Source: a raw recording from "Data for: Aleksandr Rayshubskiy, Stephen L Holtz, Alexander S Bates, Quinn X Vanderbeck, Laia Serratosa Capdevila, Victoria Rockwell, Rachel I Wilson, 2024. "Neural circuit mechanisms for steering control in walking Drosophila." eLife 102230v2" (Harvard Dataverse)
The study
The authors study steering circuits in walking Drosophila. This collection has 177 two-photon trials of the central complex from four experimental and four control flies. Pump puffs (presumably ATP) were apparently meant to activate P-EN1 neurons through the channel P2X2.

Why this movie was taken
It is one control trial, not chosen for its content. Labels suggest GCaMP6f in E-PG compass neurons (60D05) and a P2X2 transgene without the P-EN1 driver; the fly is inferred to be tethered on a ball. Top: green is inferred GCaMP6f, magenta the red detector (source unknown). Bottom: green dF/F of the same field, black-red-yellow-white for 0 to 1.0, relative to each pixel's 20th percentile. Inferred puffs: 1.0, 7.5, 14.3, 24.5, 33.0, 43.4, 51.8 and 54.1 s; substance, dose and site are not recorded. 250 frames, 0.2421 s each, 0 to 60.5 s. Each frame averages 3 volumes of 16 planes (nominal step 6 µm), so depths overlap. Smoothed, not motion-corrected: brain movement can change dF/F. The recording is dim; scattered dF/F mottling is mostly noise. The neuropil, orientation and scale are not given; walking is not shown.

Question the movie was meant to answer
Without the P-EN1 driver, does the green signal change over the trial or around the puffs, and if so where and when?

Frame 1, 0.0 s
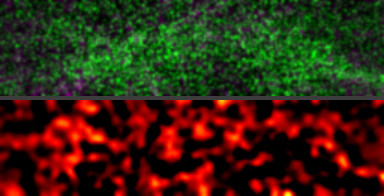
The labelled cells are probably E-PG compass neurons, whose GCaMP6f signal rises with intracellular calcium and so reports their activity indirectly. In other work, E-PG dendrites tile the ellipsoid body, where one local bump of activity tracks the fly's heading. Their axons carry it to the protocerebral bridge, where it would appear twice, once per side. There they drive P-EN neurons, which also carry turning signals and project back to the ellipsoid body with an offset, so that they push the bump around as the fly turns (PMC5440168).

ATP opens P2X2, which should excite only neurons made to express it: fly taste neurons carrying a P2X2 transgene without a driver ignored ATP (PMC7237442). Here the P-EN1 driver is apparently absent, so the puffs test for leaky P2X2 expression, effects of pressure or ATP itself, and spontaneous bump movement.

Before the first inferred puff at 1.0 s, the E-PG processes form a dim, broad arch over a darker hollow, with a fibre trailing from an outer end. This is probably the ellipsoid body seen obliquely: the upper part of the ring around its central canal, the rest cut off by the field edge. A heading bump would then fill one sector, with no partner on the other side. I call the arm beside the prominent red-detector signal the first arm. No compact region stands out in dF/F, so this frame cannot resolve a bump.

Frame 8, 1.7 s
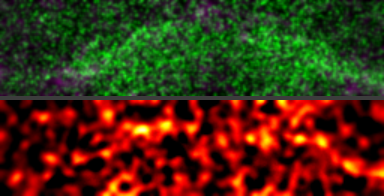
The E-PG population shows no clear response to the first inferred puff by 1.7 s, 0.7 s after it. GCaMP6f reports a strong calcium rise within a few hundred milliseconds, so a large, fast excitation should already be visible. That is what we would expect if P-EN1 cells lack P2X2, although a weak or slow effect could be hidden in this dim recording. The neuropil was dimmest in its first two frames and had levelled by about 0.7 s, so the start of the trial is a poor baseline.

dF/F is higher over and just outside the outer part of the first arm at 1.0 to 1.2 s, but this breaks up by 1.5 s, and a smaller patch was already there at 0.5 s, before the puff. By 1.7 s the strongest values lie along the upper rim of both arms. A calcium bump should fill a sector of neuropil. A thin rim is what tissue lying slightly away from its average position would give, because each baseline is set over the whole trial, and noise adds to it. A similar rim at 0.2 s needed no ATP.

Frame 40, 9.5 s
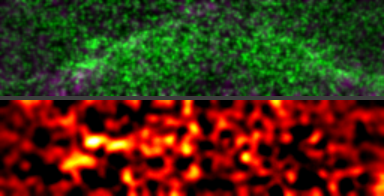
The E-PG population brightens broadly soon after 1.7 s. By 2.4 to 2.7 s the first arm is about 12% above its trial average and the second arm and middle rise less, with little change in the red-detector signal or surrounding dim tissue. The rise comes from neuropil, as calcium entry should, and it peaks about 1.5 s after the first puff. The strongest part then shifts from the first arm, through its inner end at about 3.5 s, to the middle of the arch at 5.6 to 6.3 s, and fades by 7 s. In an ellipsoid body this could be a weak bump moving round the ring. A change in focus as the recording settles is also possible.

The second puff, at 7.5 s, brings no such rise: at 8.3 s neither arm is generally brighter, and the second arm is slightly dimmer. A direct ATP effect should have recurred, so spontaneous activity is the better guess for the first rise.

At 9.5 s, the outer part of the first arm has a strong dF/F patch, also visible in GCaMP6f, and the arm as a whole is several per cent raised. The patch sits on a labelled fibre just above the arm and is strong in this one frame only, so brief calcium entry and noise both remain possible.

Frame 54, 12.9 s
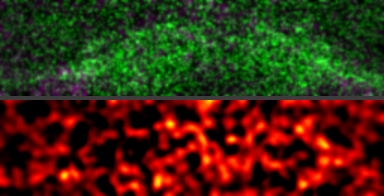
The E-PG population shows no broad change in these 3.4 s, which contain no puff. The strong patch at the outer end of the first arm at 9.5 s is largely gone by 10.0 s, a fall that GCaMP6f could show after a brief calcium transient but that noise would also give. The first arm itself stays weakly raised, by roughly 5%, until about 11.5 s, and its outermost end reaches about 15% above its usual level between 10.2 and 11.7 s. Weak activity in E-PG fibres there is possible. It comes too late and too locally to be a direct response to the 7.5 s puff.

Other dF/F patches lie near the middle and along the lower edge of the arch at 10.7 s, then elsewhere, and by 12.9 s modest patches dot both arms. None travels steadily enough to count as a moving compass bump. The E-PG cells could still hold one: a bump parked at one heading for most of the trial would be absorbed into each place's baseline. This unsettled flicker is the background against which the 14.3 s puff must be judged.

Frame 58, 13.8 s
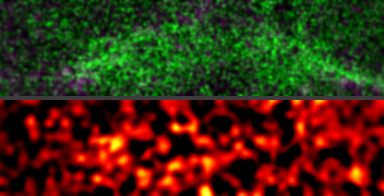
The E-PG population shows no clear activity change in the last second before the 14.3 s puff. At 13.8 s, dF/F is higher partway along the first arm and near the outer end of the second, with faint matching brightness in GCaMP6f. If this is the ellipsoid body, a heading bump should occupy one sector, so two separate patches are no sign of it. The patch in the first arm is distinct only in this frame, and many patches of similar strength come and go nearby and outside the neuropil, so photon noise is the simpler reading.

The thin fibres along the arch's upper edge also look crisper in some of these frames than in others. Their contrast varies no more than photon noise would make it, so it gives no evidence for calcium entry or tissue movement. The pre-puff state is therefore a flat, noisy one, against which a rise filling a whole sector for several frames would stand out.

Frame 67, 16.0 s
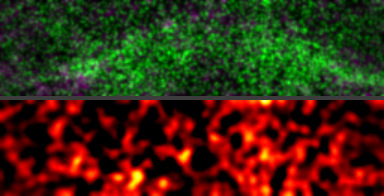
The E-PG population shows a small, brief rise in the second arm after the 14.3 s puff, but no sustained response. Two strong dF/F patches lie in that arm at 14.6 s, the right time for a fast excitation, and the arm as a whole climbs to about 6% above its pre-puff level at 15.1 and 15.3 s. By 15.6 s it has fallen back. The first arm changes little.

The rise fills a stretch of neuropil, with GCaMP6f also brighter there, as a weak calcium transient confined to one sector should. In the ellipsoid body it needs no partner in the other arm. Direct drive through P2X2 would be expected to peak sooner than 0.8 s, and nothing comparable followed the 7.5 s puff, so spontaneous activity or noise is at least as likely. By 16.0 s only scattered patches remain, in other places, which still fits P-EN1 cells lacking P2X2.

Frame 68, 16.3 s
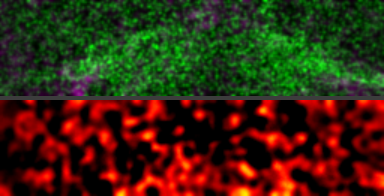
The E-PG population still shows no clear response 2 s after the 14.3 s puff. The strongest dF/F patches at 16.0 s, near the middle of the arch and along its lower side, are gone or much weaker one frame later, and new ones appear elsewhere. GCaMP6f can fade noticeably in 0.24 s, but so many scattered patches being replaced at once fits photon noise better than neurons falling silent and others taking over.

dF/F is now low across much of the upper middle of the arch, which is dimmer than usual in GCaMP6f as well, while the highest values sit along and below its lower edge. One such frame is within what noise gives. One arm looks fairly bright in GCaMP6f partway along, but dF/F there is only modest, so this is probably mostly its usual resting brightness. No sector of either arm carries the compact, filled rise that would suggest a heading bump.

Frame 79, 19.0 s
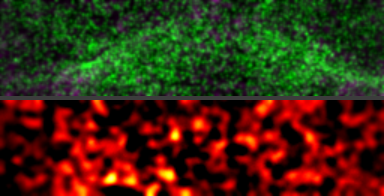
The E-PG population shows no sustained change during these 2.7 s, which contain no puff. The strongest dF/F patches lie at the middle of the arch at 17.3 s, on the first arm and near the middle at 18.0 s, and at the lower outer part of the second arm at 18.5 s. These jumps are not the continuous travel expected of a heading bump carried by turning. With nothing building up by 4.7 s after the 14.3 s puff, a large delayed response also looks unlikely.

At 19.0 s, several strong patches cluster along the lower side of the first arm. They could be a brief local calcium rise, and in the ellipsoid body one sector alone would be enough. They were absent as a group at 18.5 s, though, and the arm as a whole is hardly brighter, so noise could explain much of the cluster. The fibre along that arm's upper edge looks crisp in this frame, within the range that noise produces.

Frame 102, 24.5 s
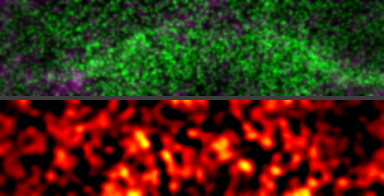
The E-PG population shows no sustained change over most of these 5.5 s, which run up to the 24.5 s puff, but the second arm brightens briefly near the end. The cluster along the first arm at 19.0 s is gone by 19.9 s, so it was at most a brief calcium rise, and dF/F is fairly even and modest at 20.9 s.

The strongest patches then lie beside the middle of the first arm at 22.6 s. By 23.3 to 23.8 s a band fills the second arm, which is about 5% brighter as a whole for three frames, most clearly at 23.6 s. That persistence across a stretch of neuropil favours weak calcium activity in one sector over noise, and it needs no puff. A turning fly could move its heading bump this way, but at 24.5 s strong patches are scattered over both arms, so no single bump can be followed.

Because this frame falls at the puff, it serves mainly as a baseline. The second arm was already raised just before, so its brightness afterwards would not by itself show an ATP effect.

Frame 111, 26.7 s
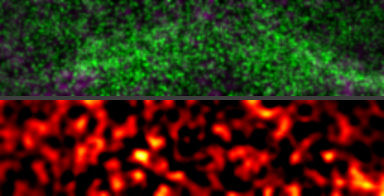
The E-PG population shows no clear response to the 24.5 s puff, again as expected if P-EN1 cells lack P2X2. At 24.8 to 25.3 s, when a fast excitation should show, the second arm is only 2 to 3% above its pre-puff mean and was already bright at 23.6 s, while the first arm is dimmer or level. The patch partway along the first arm at 24.5 s is already gone, a quick loss that fits noise or a very brief calcium rise.

The strongest later patch comes at 26.0 s, 1.5 s after the puff, near the middle of the arch on the first arm's side. It mostly breaks up by 26.2 s, when the first arm as a whole is slightly raised for about two frames. Both are small enough to be noise.

By 26.7 s, separate patches lie partway along the first arm and near the outer end of the second, but neither arm is brighter overall. A compass bump in the ellipsoid body would occupy one continuous sector, so two distant spots do not suggest one.

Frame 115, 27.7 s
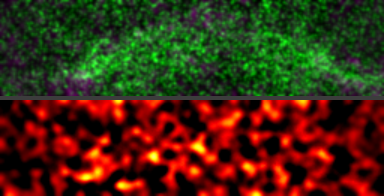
The E-PG population shows no sustained change in this second, which contains no puff. By 3.2 s after the 24.5 s puff nothing has built up, so a large delayed response to it also looks unlikely. The two separate patches at 26.7 s are gone by 27.0 s, and neither returns in place over the next few frames. A heading bump should persist or slide along the ring, so they were probably noise.

By 27.7 s, dF/F rises near the outer end of the first arm, where GCaMP6f is also fairly bright. This could be the start of a local calcium rise in one sector of E-PG dendrites, but equally strong patches lie nearer the middle and below the arm, and one frame cannot separate it from noise. Persistence in the next frames would be the test.

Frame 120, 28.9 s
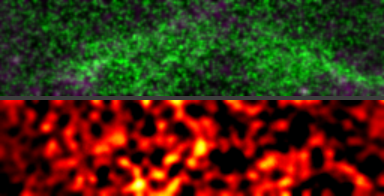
The first arm's E-PG processes brighten modestly over these 1.2 s, which contain no puff. The rise near that arm's outer end lasts longer than most patches: dF/F and GCaMP6f stay locally high from 27.7 to about 28.2 s. At 28.7 and 28.9 s the first arm as a whole is about 6% above its usual level, and the strongest part now lies nearer the middle of the arch. The second arm is not clearly raised by 28.9 s, although patches lie along its lower side.

In the ellipsoid body, a one-sided rise that shifts along the ring is what a weak heading bump would look like, and its persistence over several frames favours calcium over single-frame noise. It remains close to the strength that chance alone can reach in this dim recording, so I treat it as a possibility. It begins more than 3 s after the 24.5 s puff, so a direct ATP effect is unlikely.

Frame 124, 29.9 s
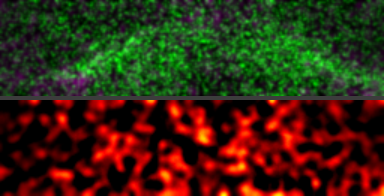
The E-PG population shows no sustained change over this second, which contains no puff, and nothing delayed has emerged 5.4 s after the one at 24.5 s. The first arm's rise at 28.7 to 28.9 s has faded by 29.2 s. The signal near the middle of the arch holds on a little longer, about 8% above its usual level until 29.4 s. With the rise at the outer first arm at 27.9 s, this could be a weak bump sliding inward along the ring over about 1.5 s, though noise can reach the same strength.

At 29.4 s a cluster fills the inner part of the second arm, which is about 7% brighter as a whole, then breaks up by 29.6 s. It lasts a single frame, so it was at most a very brief calcium rise. By 29.9 s only small patches remain near the middle and along both arms, with no clear matching rise in GCaMP6f.

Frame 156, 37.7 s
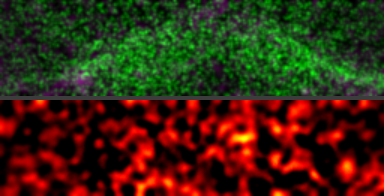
The E-PG population gives its best-timed candidate response just after the 33.0 s puff. In the first full frame after it, at 33.3 s, the second arm is about 10% above its pre-puff level, with dF/F raised across its inner and central part. It stays near 8% at 33.5 s and decays over roughly a second, with the raised area nearer the middle by 33.8 s. The first arm rises only slightly. Neither the red-detector signal nor the surrounding dim tissue jumps, and the arch does not move, so this looks more like calcium in one sector than an optical change or a shift.

It could be a leak of P2X2 expression, a pressure effect, or spontaneous E-PG activity that happened to fall there. The second arm had brightened without a puff at 23.6 s, the middle was slightly raised at 31.1 to 32.3 s, and the earlier puffs gave no equally prompt rise. Coincidence is therefore a fair guess.

By 35.0 s dF/F is modest and fairly even, and at 37.7 s only small patches remain, so nothing was sustained. That still fits P-EN1 cells lacking P2X2.

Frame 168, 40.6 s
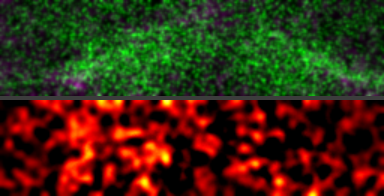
The E-PG population shows no sustained change over these 2.9 s, which contain no puff, and a large delayed response to the one at 33.0 s now looks unlikely. The patch near the middle at 37.7 s is gone by 38.1 s. The strongest later patches are just as brief: at 39.1 s one lies well above the first arm, outside the neuropil outline, which shows how strong the background fluctuations can be, and at 40.1 s a compact one lies low in that arm, then weakens and shifts.

By 40.6 s, dF/F looks higher over much of the first arm and low over much of the second. A bump in the ellipsoid body could be one-sided in this way, but the difference is small: in GCaMP6f neither arm departs from its usual level by more than ordinary frame-to-frame noise, and the raised area extends above the arm. There is therefore no good evidence for calcium entry here. This uneven background precedes the 43.4 s puff.

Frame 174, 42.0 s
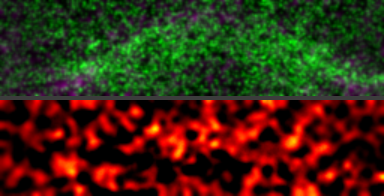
The E-PG population shows no sustained change over these 1.4 s, which contain no puff. The patches over the first arm at 40.6 s thin out by 41.1 s, and by 42.0 s much of that arm's middle is low. They were at most a brief calcium rise, and noise is the simpler reading. A strong patch low and toward the middle at 40.8 s is just as short-lived.

The lower side of the second arm is a little more repeatable: patches appear there at 41.3 s, grow into a compact cluster at 41.8 s, and are weaker at 42.0 s. Weak activity in that sector is possible, since a single ellipsoid-body sector needs no partner in the other arm. The arm as a whole is only 2 to 3% above its usual level, however, so this cannot be told from noise, which is strong where the field cuts the neuropil.

At 42.0 s, modest patches span the middle and both arms, so similar patches after the 43.4 s puff would not show an ATP effect.

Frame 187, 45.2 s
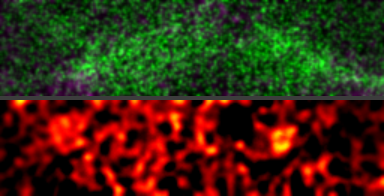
The E-PG population shows no clear, sustained response to the 43.4 s puff, the sixth, which still fits P-EN1 cells lacking P2X2. At 43.7 s, when a fast excitation could already show, strong dF/F patches dot both arms and the area near the middle, and each arm is 2 to 3% brighter. By 44.2 s they have given way to patches elsewhere and the second arm is well below its pre-puff level. By 44.7 s dF/F is low over much of the arch. The prompt rise in the second arm after the 33.0 s puff is therefore not repeated, which weakens an ATP explanation for it.

At 45.2 s, 1.8 s after the puff, a compact patch lies on the inner part of the second arm, with GCaMP6f also locally bright. A patch lay close by at 43.7 s but was absent between, so this is not one continuous response, and the arm as a whole is at its usual level. A broad, weaker rise lies above the first arm, mostly outside the neuropil. Noise is the simplest reading, and persistence would be needed to favour calcium.

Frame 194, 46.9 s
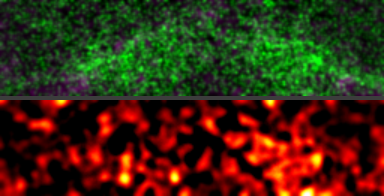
The E-PG population shows no sustained response to the 43.4 s puff by 3.5 s after it, but the second arm ends this interval with one of its clearest rises. The compact patch on its inner part at 45.2 s is gone by 45.4 s, so that was noise or at most a very brief calcium rise. By 46.2 s dF/F is low over much of the arch.

At 46.7 s patches gather along the second arm's lower side, and by 46.9 s they form a broad cluster across the arm. GCaMP6f brightens there too: the arm as a whole is about 9% above its usual level and its central sector about 12%. This fills a sector of neuropil, as calcium entry into E-PG dendrites should, and the brain shows no sudden shift at this moment. The first arm stays at its usual level, which is what one bump in the ellipsoid body would give. It is the same region that brightened at 15.1, 23.6 and 33.3 s, so recurrent weak activity at one place on the ring is a reasonable guess. Such a late start makes a direct P2X2 response unlikely.

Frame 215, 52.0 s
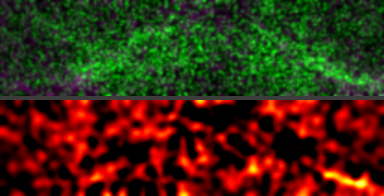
The E-PG population shows no broad response in the frame at 52.0 s, which falls at or barely after the 51.8 s puff, so a fast excitation could still be rising. The second arm's rise outlasts 46.9 s: it stays a few per cent up, mostly along the arm's lower side, until about 47.9 s and is gone by 48.6 s. Lasting about a second, with a peak and a decay, favours a local calcium transient over noise, now ended. From 49.6 to 51.0 s only scattered patches remain, with no travelling bump.

At 52.0 s the fibre leaving the second arm's outer end, perhaps E-PG axons bound for the gall, carries the strongest dF/F streak this place has shown. It lasts one frame at that strength, while the arm's middle is low. Calcium entering the axons is possible. A slow drift of the brain may contribute, since it has been carrying the arch little by little toward its cut-off side and raising dF/F along the fibre's flank. The adjacent red-detector signal is only slightly low, within its usual noise, so it does not show a sudden shift.

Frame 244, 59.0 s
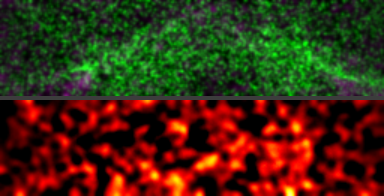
The E-PG population shows no clear, sustained response to the puffs at 51.8 and 54.1 s, again consistent with P-EN1 cells lacking P2X2. After 51.8 s neither arm leaves its usual level, including at 53.2 s. After 54.1 s the first arm is about 6% up at 54.9 s and the second about 6% up at 55.2 s, each for a single frame, and both are level at 55.4 s. A weak or very brief effect could be missed.

The second arm's outer streak is gone by 53.2 s, and a weaker dF/F patch returns there at 54.4 s. The red-detector signal beside it is near its average at 54.4 s, so it gives no sign of a sudden displacement. The brain's slow drift is largest at about 54 s, which could help raise dF/F along that fibre; calcium and noise remain possible.

A band of patches runs from the middle into the second arm at 56.6 s but has broken up by 57.8 s. At 59.0 s a broader cluster fills that arm, with GCaMP6f also about 7% brighter and its central sector about 11%, in the same place as at 46.9 s. Local E-PG activity in one ellipsoid-body sector is possible, but this is one frame. It comes almost 5 s after the last puff, which argues against direct P2X2 excitation.

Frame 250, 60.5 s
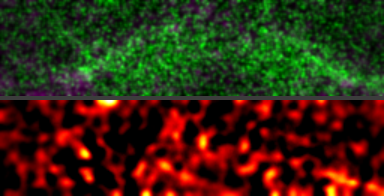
The E-PG population ends the trial without a sustained change, 6.4 s after the last puff. The cluster across the second arm at 59.0 s is gone by 59.3 s, when that arm is back at its usual level, so it was at most a very brief calcium rise. Stronger patches line up on that arm's inner part at 59.8 s, but they too are gone a frame later.

By 60.5 s dF/F is raised at the second arm's lower outer end, along the fibre, where GCaMP6f is also fairly bright. Calcium entry is possible, but slow drift of the brain has been raising dF/F along that fibre late in the trial, so displacement is at least as likely. The strongest patch lies above the first arm, outside the neuropil, and is probably noise.

Across the trial, no change reliably follows the puffs, as expected without P2X2 in P-EN1 cells. The two best-timed rises, both arms at about 2.4 s and the second arm at 33.3 s, were not repeated after other puffs. This is limited evidence: no unmistakable heading bump was resolved either, so modest responses could be missed, and ATP delivery is unconfirmed.

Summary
E-PG compass neurons normally hold a bump of activity in the ellipsoid body that tracks heading, and send it to the protocerebral bridge. P-EN neurons there help move the bump as the fly turns (PMC5440168). This control apparently lacks the P-EN1 driver, so ATP should find no P2X2 on those cells.

The E-PG processes kept a dim arch around a dark hollow from 0 to 60.5 s. Other flies in this collection show a ring with a dark centre in the same view, so this is probably the ellipsoid body, cut off by the field, where one bump needs no partner. Activity was weak. Both arms brightened at about 2.4 s, most in the first arm (about 12%), and the raised part moved to the middle by 6 s. The second arm rose briefly at 15.1 to 15.3, 23.6, 33.3 to 33.5, 46.9 to 47.9 and 59.0 s, by about 5 to 10%. No clear bump was followed round the ring, but one parked at a single heading would be hidden in the baseline. The brain drifted slowly; the fibres' apparent sharpening and blurring was no more than noise.

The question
The movie answers this partly. GCaMP6f fluctuates locally, but no sustained or repeatable change follows the eight puffs. The most useful frames are 1.7 to 2.7, 8.3, 14.6 to 15.6, 24.8 to 25.3, 33.3 to 34.0, 43.7 to 44.7 and 52.0 to 55.4 s. Two rises had suggestive timing: both arms, peaking about 1.5 s after the first puff, and the second arm, about 10% within a frame of the fifth. The 7.5, 24.5, 43.4 and 51.8 s puffs gave nothing comparable, and similar second-arm rises came without puffs at 23.6, 46.9 and 59.0 s. Averaged over the eight puffs, the second arm rises about 2% in the first half second, barely beyond what randomly chosen times give, and the first arm not at all. This argues against a large response without the driver. It cannot exclude a weak or occasional one, because noise is substantial, no bump was resolved, and ATP delivery is unconfirmed.

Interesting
First, the same sector of the second arm brightened repeatedly, in both GCaMP6f and dF/F, while the first arm stayed low. This could be a weak bump waxing and waning at one heading. Confidence in calcium is moderate for 33.3 and 46.9 s, which decayed over about a second, and low for the rest. Brighter imaging aligned to walking would test it.

Second, the early rise shifted from the first arm to the middle over about 4 s, and a fainter one moved inward along the first arm at 27.9 to 29.2 s. These may be travelling bumps, but the first overlaps the settling of the recording and the second is within reach of noise. Walking data and visual cue rotation would help decide.

Third, other control flies in this collection show bumps that raise a sector by half to more than its whole baseline, whereas here rises stayed near a tenth. The fly may have stood still, or expression, depth or tissue health may have limited the signal; I cannot say which. The streak on the second arm's outer fibre at 52.0 s may be axonal calcium, noise or slow drift. A structural marker in the same cells and ATP-free puffs would separate these.

